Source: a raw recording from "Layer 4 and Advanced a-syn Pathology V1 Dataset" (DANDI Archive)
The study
The authors injected alpha-synuclein preformed fibrils, which seed Lewy-like aggregates, into mouse primary visual cortex (V1) and imaged neuronal calcium there in vivo, 3-6 months later for layer 4 and 11-13 months later for advanced pathology.

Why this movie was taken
It is one of many runs collected to follow V1 activity; nobody chose it for what it shows, and it may be uneventful. It is a visual stimulation run (labelled DG, read as drifting gratings) in a live Scnn1a-Cre:GCaMP8s mouse 5 months after injection; whether of fibrils or control is not stated. Two-photon imaging of GCaMP8s, mainly in layer 4 excitatory neurons; it brightens when they fire and does not label aggregates. Left: fluorescence, fixed contrast. Right: dF/F of the same field against each pixel's 30th percentile in this clip, 0% (black) to +84% (white); fine speckle is noise, embossed edges are tissue motion. The clip is 59.6 s, 150 frames 0.4 s apart, each averaging 4 raw frames (10 Hz), from raw frames 627-1226 of 1500, so brief events are blurred. Rigidly aligned (largest shift 3 px), smoothed, not bleach-corrected. Stimulus times, depth and scale are not given; the view may be rotated or mirrored.

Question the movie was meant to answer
Which labelled V1 cells, if any, change in calcium during the visual stimulation run, when, and how are any changes distributed across cells and time?

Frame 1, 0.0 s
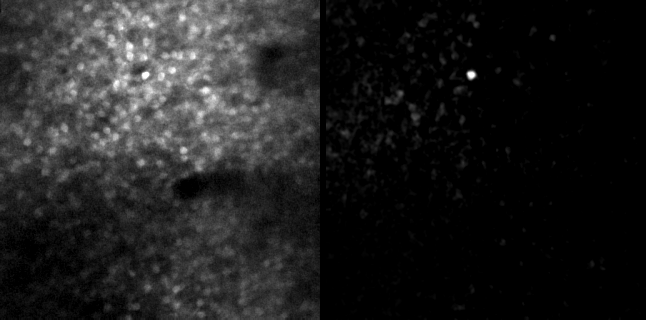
A dense sheet of mainly layer 4 excitatory neurons in mouse V1 is mostly near its calcium baseline as the clip opens, with one cell strongly active. These small, closely packed neurons receive visual input from the thalamus and recurrent input from each other, and pass it on mainly to layer 2/3. When one spikes, voltage-gated channels admit calcium, GCaMP8s binds it and brightens, and the signal decays as calcium is cleared. In other mouse V1 recordings, about 90% of layer 4 neurons respond to some drifting grating (PMC7092962), but each cell is tuned, so any one grating should drive only part of the sheet. The run asks which cells respond, and when; the wider study asks whether seeded alpha-synuclein aggregates alter this activity, but aggregates are unlabelled here and this animal's treatment is not stated.

Labelled somata crowd one half of the field, while the dark, cell-free gaps are probably blood vessels or their shadows; the dimmer half may reflect vessel shadowing, depth or weaker expression. One soma beside a small dark gap reaches the top of the dF/F scale, so it has probably just fired a burst. Its neighbours show only faint, scattered signal, close to noise, which argues against a population-wide event. Without stimulus times, this could be a grating response or spontaneous firing.

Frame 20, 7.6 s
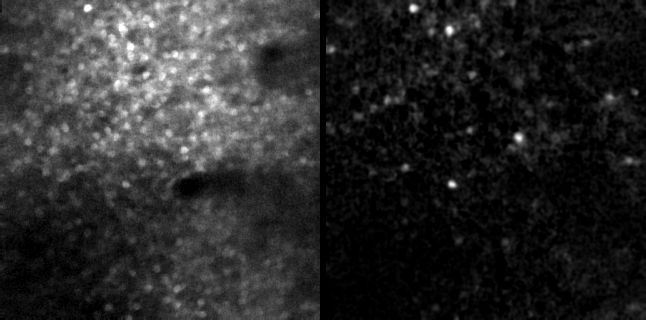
A new, sparse set of neurons has become active while the cell that opened the clip winds down, so activity has passed to different, scattered cells rather than spreading through the sheet. The soma beside the large dark vessel-like gap rises between 2.8 and 3.6 s, peaks near 4.8 s and is already fading. A cell at the field edge and another within the dense region are clearly up by 5.2 s and stay high, while a further soma near that edge climbs slowly and then jumps between 6.4 and 6.8 s.

Because GCaMP8s normally decays in well under a second or so after brief firing, these seconds-long elevations probably reflect continued spiking. The opening cell's slow fall, still incomplete at 7.6 s, likewise suggests tapering firing more than a single burst. Two dense-region cells switch on together at 4.4 s, which could mark a grating that suits them, but a change in arousal or spontaneous firing is equally open. The faint, widespread signal waxes and wanes without a trend, so it may be neuropil, noise or motion.

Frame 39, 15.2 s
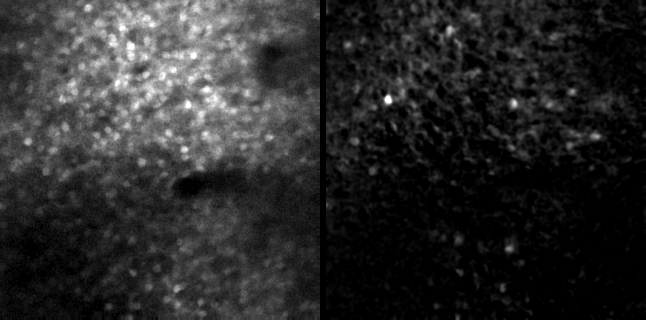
Activity keeps turning over among scattered neurons, mostly in staggered steps. The field-edge cell that was high at 7.6 s fades to a low level by 9.6 s, while the dense-region cell falls to a weaker level by then and has a second, smaller rise near 13 s. Two widely separated cells, one near the side edge of the dense region and one by the far end of the large vessel-like gap, come on together at 10.0–10.4 s and are up again at 14.4 s. Their shared timing could come from common input or chance. Others take turns of a few seconds: a soma beside the gap is up from 8.4 to 10.8 s, and one beyond it from 11.6 to 14.8 s. Another soma near that gap stays elevated, unevenly, until about 13.6 s, dims at 14.0 s and is at baseline by 15.2 s. Calcium from a single burst should clear much faster, so these cells probably kept firing or fired repeated bursts.

Two somata in the dense region then brighten sharply from near baseline, one reaching almost the top of the scale at 14.8 s and the other at 15.2 s. These selective responses could reflect successive gratings or spontaneous firing. The diffuse signal flickers and turns streaky at 15.2 s, suggesting tissue motion rather than population recruitment; a focus shift could also exaggerate the newest onset.

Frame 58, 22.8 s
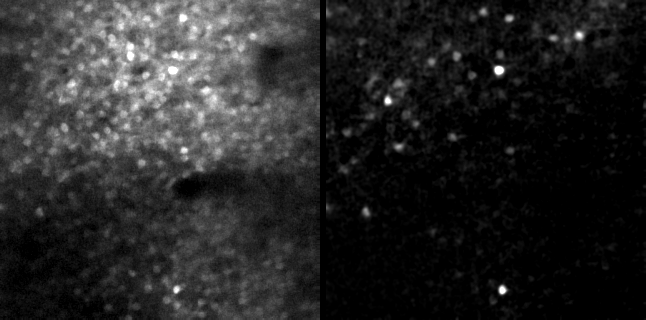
Several scattered neurons become active together between 17.6 and 19.2 s, so firing is no longer purely staggered. A soma at the field edge in the dense region rises most strongly, alongside weaker neighbours. Most are still up, though weaker, at 22.8 s. One of them stays moderate until 21.6 s and then jumps to the top of the scale at 22.0 s, suggesting a late surge in spiking. A soma across the large vessel-like gap flashes at 18.4 s, falls back, then becomes bright by 21.6 s and peaks at 22.0–22.8 s, and another near the second large dark patch rises over 21.6–22.4 s, along with weaker cells in the dense region. A shared grating could recruit such a subset, but so could a change in arousal or local recurrent drive.

Of the two cells that brightened at 14.8–15.2 s, one fades by 16.4 s, while the other remains elevated through 22.8 s, about eight seconds, probably by repeated firing. Its persistence after the streaks clear makes my focus-shift explanation unlikely for that cell. The diffuse signal falls at 18.8–20.8 s while somata stay up, then partly returns, again arguing against whole-population recruitment.

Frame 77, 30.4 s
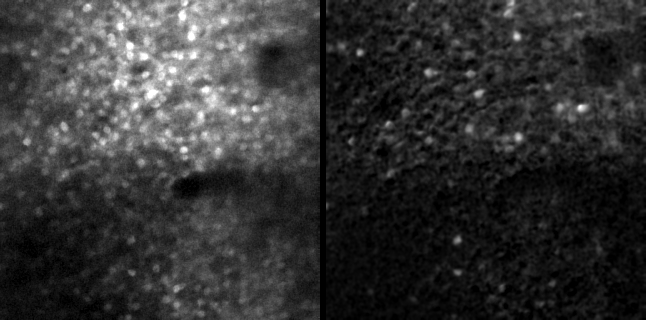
The set of cells active at 22.8 s hands over to a largely different set, again in staggered steps. The brightest soma, in the dense region near the small gap, stays at the top of the scale through 26.8 s, dims sharply by 28.0 s and is near baseline by 30.4 s; almost five seconds at that level implies sustained spiking that then stopped. The dense-region cell that came on at 14.8 s also winds down at 27–28 s, after about 13 s of elevation, the longest continuous bout so far. The bright soma beyond the large gap fades earlier, over 24–26 s. Another dense-region cell peaks at 24.4–25.2 s. A field-edge soma jumps to near the top at 25.6 s and declines slowly until 30.4 s, when a separate group below the other large dark patch, weakly up since 28.8 s, brightens. Successive gratings could select these sets, but so could spontaneous firing.

The diffuse signal rises in the dense half at 26.4 s, falls field-wide by about a tenth at 28.0 s, then returns by 28.8 s. Shared neuropil activity, perhaps arousal-linked, could contribute, but embossing at 30.4 s shows tissue motion, so the weakest new onsets are uncertain.

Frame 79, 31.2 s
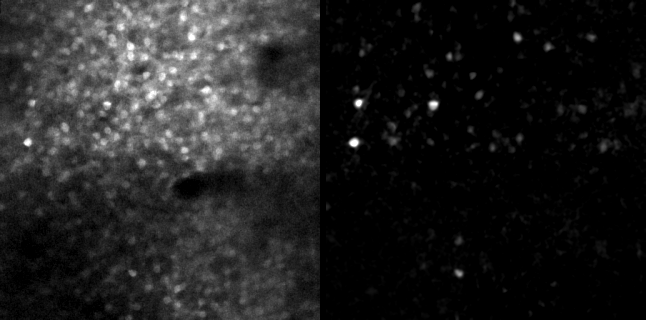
Three neurons switch on together: two at the field edge of the dense region, several cell widths apart, and a third further in. All three go from near baseline at 30.4 s to near the top of the dF/F scale at 30.8 s, and they stay high at 31.2 s even as the surrounding signal falls. GCaMP8s rises quickly, so this probably reflects a strong spike burst or sustained firing. About four weaker cells elsewhere come on in the same frame, making this more concerted than independently timed onsets would readily produce. Such tight timing suggests shared input, perhaps a grating they all prefer, though local recurrent drive or an arousal change remains possible.

The group below the other large dark patch was already fading at 30.8 s, before the background fell, consistent with brief firing. One soma beyond the large gap remains active, while its neighbour dims.

The diffuse signal falls across both halves and within the vessel-like gaps between 30.8 and 31.2 s, as it did at 28.0 s. Cell bodies stay sharp and their contrast drops less than the diffuse glow, so synchronous quieting of neuropil, including out-of-focus processes, fits better than a focus shift; an overall brightness change could contribute. The dimming of weaker cells at 31.2 s is therefore not clear evidence that they stopped firing.

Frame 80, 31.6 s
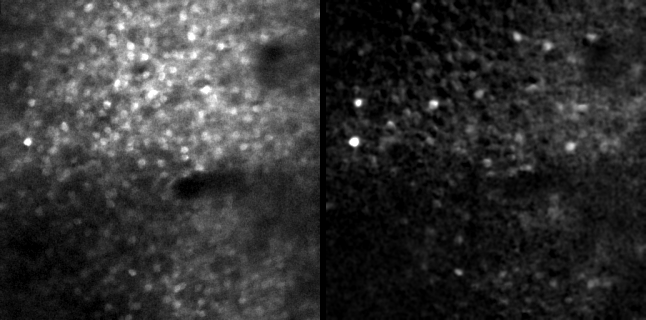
The trio that switched on together is still firing, and its members differ only slightly. The stronger field-edge neuron sits at the top of the dF/F scale and the other field-edge cell holds close to its previous level, while the third, further in, dims modestly. That dimming occurs as the surrounding signal rises, so a general brightness loss does not explain it, although motion could contribute.

One further soma, in the dense region between the large gap and the other dark patch, goes from baseline to bright within 0.4 s. Its compact shape, without a dark partner, favours a real spike burst over displacement. The group below the dark patch, which had dimmed with the background, brightens again too, so its cells may have fired again or merely lost the masking effect of the collapse.

The diffuse signal returns unevenly, strongest around that new soma, but paired dark and bright edges, including along the large gap, show sideways tissue motion. That motion makes weak signals in this frame unreliable, yet it does not explain the collapse at 31.2 s, when the cells themselves stayed in focus.

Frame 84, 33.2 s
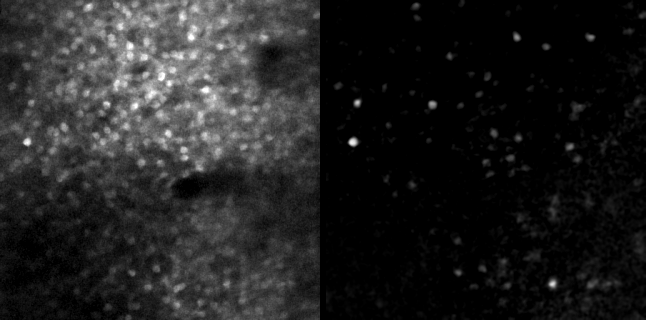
Active neurons become more numerous and more widely scattered, with no wave or field-wide recruitment. The soma between the large gap and the other dark patch peaks at 32.0 s, then weakens. Beyond the large gap, another neuron climbs from 31.6 s, is bright by 32.4 s and still strong at 33.2 s, consistent with a burst followed by continued spiking. Three somata beside the other dark patch peak at 32.0–32.4 s and then decline. They are different cells from the group that lit up below the patch at 30.4 s, which has faded again by 32.4 s; two of the three had already been up at 30.8 s, and one of those since 28.4 s, so their peaks probably reflect continued or renewed firing.

The strongest field-edge neuron stays near the top of the scale until 32.8 s and is only slightly lower at 33.2 s. Its two partners decline but remain clearly elevated, so shared onset was followed by gradual, unequal tapering.

By 33.2 s the diffuse signal has collapsed across the dense half, while compact somata, including a faint group beside the large gap, remain visible and sharp. With little embossing, neuropil quieting is a likelier cause than a focus shift, though a brightness change could also contribute. The accompanying dimming of cells is therefore ambiguous.

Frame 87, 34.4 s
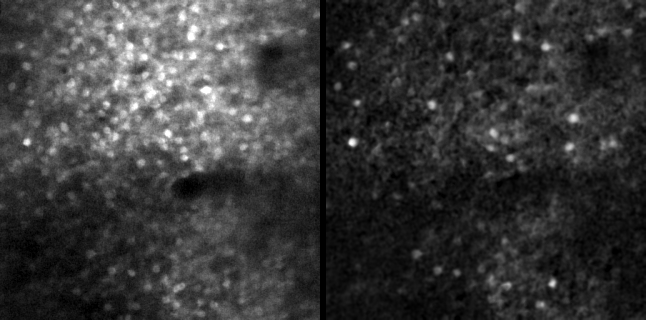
Firing is renewed in a scattered subset of neurons, while others wind down. Between the large gap and the other dark patch, one soma goes from an indistinct smear at 33.6 s to a compact, bright signal at 34.0 s and strengthens further, consistent with a fresh burst followed by continued spiking. Two somata beside the dark patch that had sunk low at 33.6 s rise again by 34.4 s, as does the inner member of the trio. Beside the large gap, part of the faint group strengthens from 34.0 s, and several weak somata appear beyond the gap by 34.4 s.

The strongest field-edge neuron remains bright. Its neighbour stays almost flat while the background climbs around it, so its excess over the surroundings shrinks and reduced firing is likely.

The diffuse signal jumps across both halves between 33.6 and 34.0 s. Fluorescence inside the vessel-like gaps rises by about the same fraction, roughly an eighth, and the gaps look dark in dF/F only because dim areas are damped there. The gaps therefore cannot separate a brightness change from out-of-focus neuropil glow, but cell contrast rises less than the diffuse light, which favours neuropil. The weakest new onsets remain uncertain.

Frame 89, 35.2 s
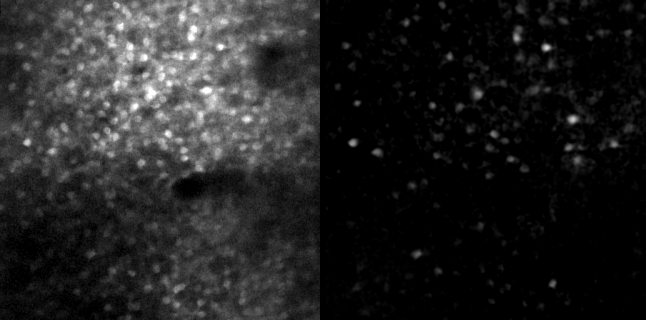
A few more neurons are recruited or fire again as the shared background peaks and falls. Two somata weak or indistinct at 34.4 s are clear by 34.8 s and persist at 35.2 s: one within the dense region, which had also been up at 30–32 s, and the other a neighbour of the strongest field-edge neuron. A third, near the end of the large gap, emerges more gradually. Their rise while the background is level or falling makes real spiking likely. The soma between the large gap and the other dark patch and another close to that patch peak at 34.8 s and stay bright, consistent with continued firing.

The strongest field-edge neuron drops to about half of full scale, its two trio partners fall to a low level, and the brightest soma beyond the large gap weakens. The strongest neuron and the one beyond the gap were already fading by 34.8 s, before the main collapse, so reduced firing probably contributes.

The diffuse signal then falls by about 14% across the field within 0.4 s, much as at 28.0, 31.2 and 33.2 s. Cells stay sharp and lose less contrast than the diffuse light, which makes repeated focus shifts unlikely and favours shared neuropil quieting, perhaps following a stimulus or arousal change. A brightness change may add to it, leaving weaker dimming ambiguous.

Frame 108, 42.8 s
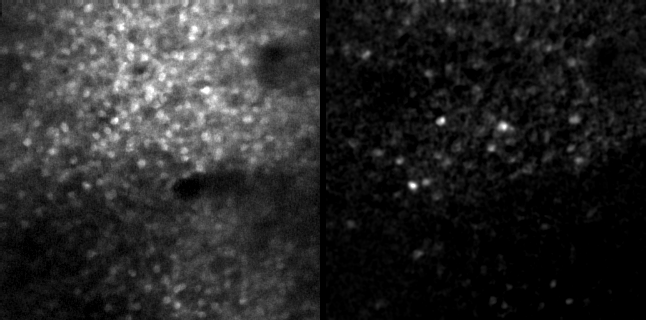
Firing becomes spatially clustered for a time: a group of neighbouring neurons in the dimmer half, beyond the large gap and near the field edge, comes on at 36.4 s and peaks at 36.8–37.2 s. The diffuse signal around them rises too, but several somata stay bright at 37.6 s as it falls, supporting real spiking. Most then fade by about 38.8 s, one of them firing again near 41.2 s, while a cell that had been active since 32 s is still visible through the field-wide collapse at 39.2 s and nearly gone by 42.8 s. In mouse V1, orientation preference is largely intermixed but similarly tuned cells cluster weakly over tens of micrometres (PMC4974656), so shared tuning, shared retinotopic input and local excitation are all possible, and a focus shift could exaggerate the effect.

Across the large gap, a dense-region soma peaks around 36.4 s and fades after 38.0 s. Cells beside the other dark patch are bright at 40.4 s and fade by 42.8 s. Three other, scattered somata then brighten sharply between 41.6 and 42.8 s, two in the dense region and one at its border, consistent with new bursts. Motion at 40.4 s leaves weaker signals uncertain.

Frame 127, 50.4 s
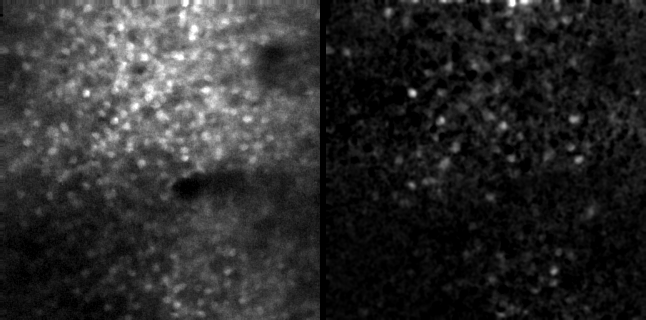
Firing passes to new, widely separated neurons, and several then fade over seconds. Of the three somata that brightened at 42.8 s, one dense-region cell falls to about half by 43.2 s and is weak from then on. The border cell peaks again at 44.4 s and holds a moderate level until 48.4 s, while the third dims by 45.2 s and brightens again at 48.0 s, consistent with renewed firing.

Between 44.0 and 45.2 s, two distant cells, one in the dense region and one beyond the large gap, rise from near baseline to the top of the scale. Both dim, rise again at 48.0 s and remain visible at 50.4 s, weaker, so repeated spiking is more likely than a single burst. A shared stimulus could time both, but so could chance. A cell by the end of the large gap rises at 44.0 s, weakens, then peaks at 48.0 s, suggesting a second burst. Six cells come on together at 48.0 s, but the background rises in the same frame, so this joint onset may be partly apparent.

The diffuse signal collapses at 43.2 s, 46.8–47.6 s and 48.8–49.2 s while bright somata persist, so their activity does not simply follow the background. Motion near the gap at 48.0 s and smearing at the field edge at 50.4 s make new signals there unreliable.

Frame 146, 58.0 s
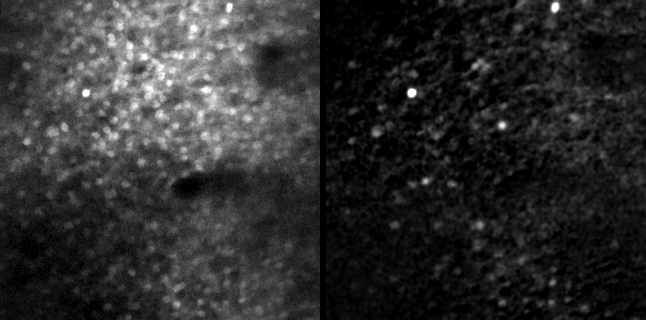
Neurons that had been winding down fire again as the clip nears its end, so repeat activation is as prominent as new recruitment. At 50.8 s two distant cells jump together within one frame: a central dense-region soma and the side-edge neuron that was the strongest of the trio at 31 s. The side-edge neuron goes from baseline to the top of the scale, holds until about 54 s and declines until 58 s, slow enough to imply sustained then tapering firing. The central cell weakens sooner, and by 54.4 s it and another dense-region soma, both active at 50.4 s, are low. Both then surge to the top of the dF/F scale by 56.4–56.8 s, the central one within 0.4 s; a field-edge soma, rising from 55.6 s, joins them. They stay at the top when the background drops again at 56.8 s, so renewed spiking is a better explanation than uniform brightening. Their return together hints at shared input, perhaps a repeated grating, but chance or recurrent drive remains possible.

Close neighbours beside the small gap become active in turn, one from 51.6 s and weaker ones through 57.6 s, whereas a cell at the far edge beyond the large gap is prominent only at 51.6–52.0 s. A soma at the dense region's border peaks at 56.4 s. Streaks at 58.0 s indicate motion, leaving weak late signals uncertain.

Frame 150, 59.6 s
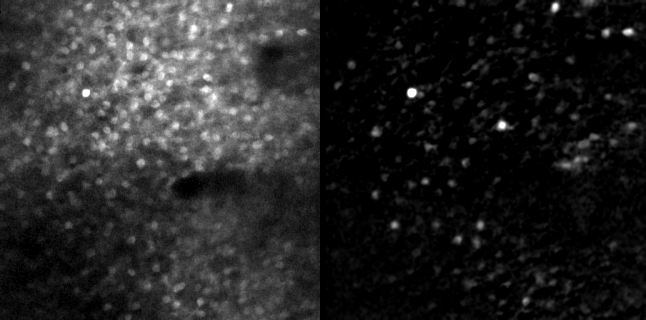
Two neighbouring neurons beside the other dark patch begin a strong bout just before the clip ends, while some cells already active keep spiking. Both come on at 58.8 s, after a weaker rise at 51.6 s; at 59.2 s the outer one is near the top of the dF/F scale and the inner one reaches about 70% of it. They dip somewhat but stay far above their surroundings as the background falls at 59.6 s, so calcium entry fits better than a field-wide brightness change. A central dense-region soma weakens until 58.4 s, then surges by 59.2 s, consistent with a renewed burst, while the brightest soma holds at the top throughout. In the dimmer half, one soma brightens from 58.0 s and another holds a moderate level. The close neighbours beside the small gap fade.

Near the dense region's border, an elongated patch appears at 58.8 s and outlasts the background's fall. Its smeared shape suggests local neuropil or several overlapping cells, though motion at 58.8 s may contribute.

Across the clip, activity remained sparse and kept turning over, with repeat firing but no evident travelling wave. Without stimulus times, grating responses cannot be separated from spontaneous or arousal-linked firing.

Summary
In mouse V1, layer 4 excitatory neurons combine thalamic visual input with recurrent input from each other. Spiking admits calcium, which GCaMP8s reports as brightening. Here a dense sheet of neurons stayed mostly near baseline while small, changing sets became active. One soma was strongly active at 0.0 s. Scattered cells then took mostly staggered turns until 15.2 s, and several rose together at 17.6–19.2 s. One dense-region soma stayed at the top of the scale from 22.0 to 26.8 s, another stayed elevated from 14.8 to about 27.6 s, and three cells, with about four weaker ones, switched on together at 30.8 s. Neighbours beyond the large gap were active together around 36.4–37.6 s. Two distant cells rose at 44.0–45.2 s, one of the 30.8 s trio fired again from 50.8 s, and two weakening cells surged again by 56.8 s. The strongest elevations lasted seconds, so spiking there was probably sustained or repeated. The diffuse signal repeatedly fell and returned, probably through shared neuropil activity with some brightness change. No travelling wave was evident.

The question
Partly answered. A minority of labelled neurons clearly changed, at different times throughout the clip: about 90 cells rose at least a third above their surroundings, perhaps a fifth of the soma-like spots in view. They were scattered across both halves, with about three quarters in the dense region, where labelled cells are also easier to see. The frames at 0.0, 22.8, 33.2, 42.8 and 59.6 s show largely different active sets, and 30.8 s shows the tightest joint onset, more than independently timed onsets would readily produce. Without stimulus times, I cannot say which changes were visual responses, nor assign orientation preference; a spontaneous run from the same mouse, two months earlier, shows similar sparse, scattered turnover, so the pattern alone does not reveal the gratings. Motion and background collapses leave weak events uncertain. Aggregates are unlabelled and treatment is not stated, so nothing here bears on alpha-synuclein's effect.

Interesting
1. Some neurons stayed bright for seconds, such as the soma at 22.0–26.8 s and the one elevated for about 13 s from 14.8 s. This could mean sustained visual drive, recurrent excitation or altered excitability. I am confident in the long elevations, not their cause; equally long ones occur in the spontaneous run. Stimulus-aligned traces with spike inference, compared between fibril and control mice, would test it.

2. The diffuse signal fell by about 10–15% within 0.4 s at several times, including 31.2 and 35.2 s, while some somata stayed bright. Cells kept their sharpness and lost less contrast than the diffuse light, which argues against focus shifts and suggests shared neuropil quieting plus some brightness change. Neuropil in mouse V1 is known to fluctuate coherently over at least 200 µm (PMC5519560). Fluctuations of similar size also occur in the spontaneous run and in other mice, so they need not be stimulus-locked. Simultaneous imaging of a calcium-insensitive red marker, with pupil and running records, would separate these.

3. A neighbouring group beyond the large gap was active together at 36.4–37.6 s. Shared retinotopic input, weakly clustered tuning or local excitation could explain it. My confidence is low, because the whole group was recruited clearly only once and the local background also rose. Receptive-field mapping and neuropil-corrected correlations against distance, over many trials, would test it.

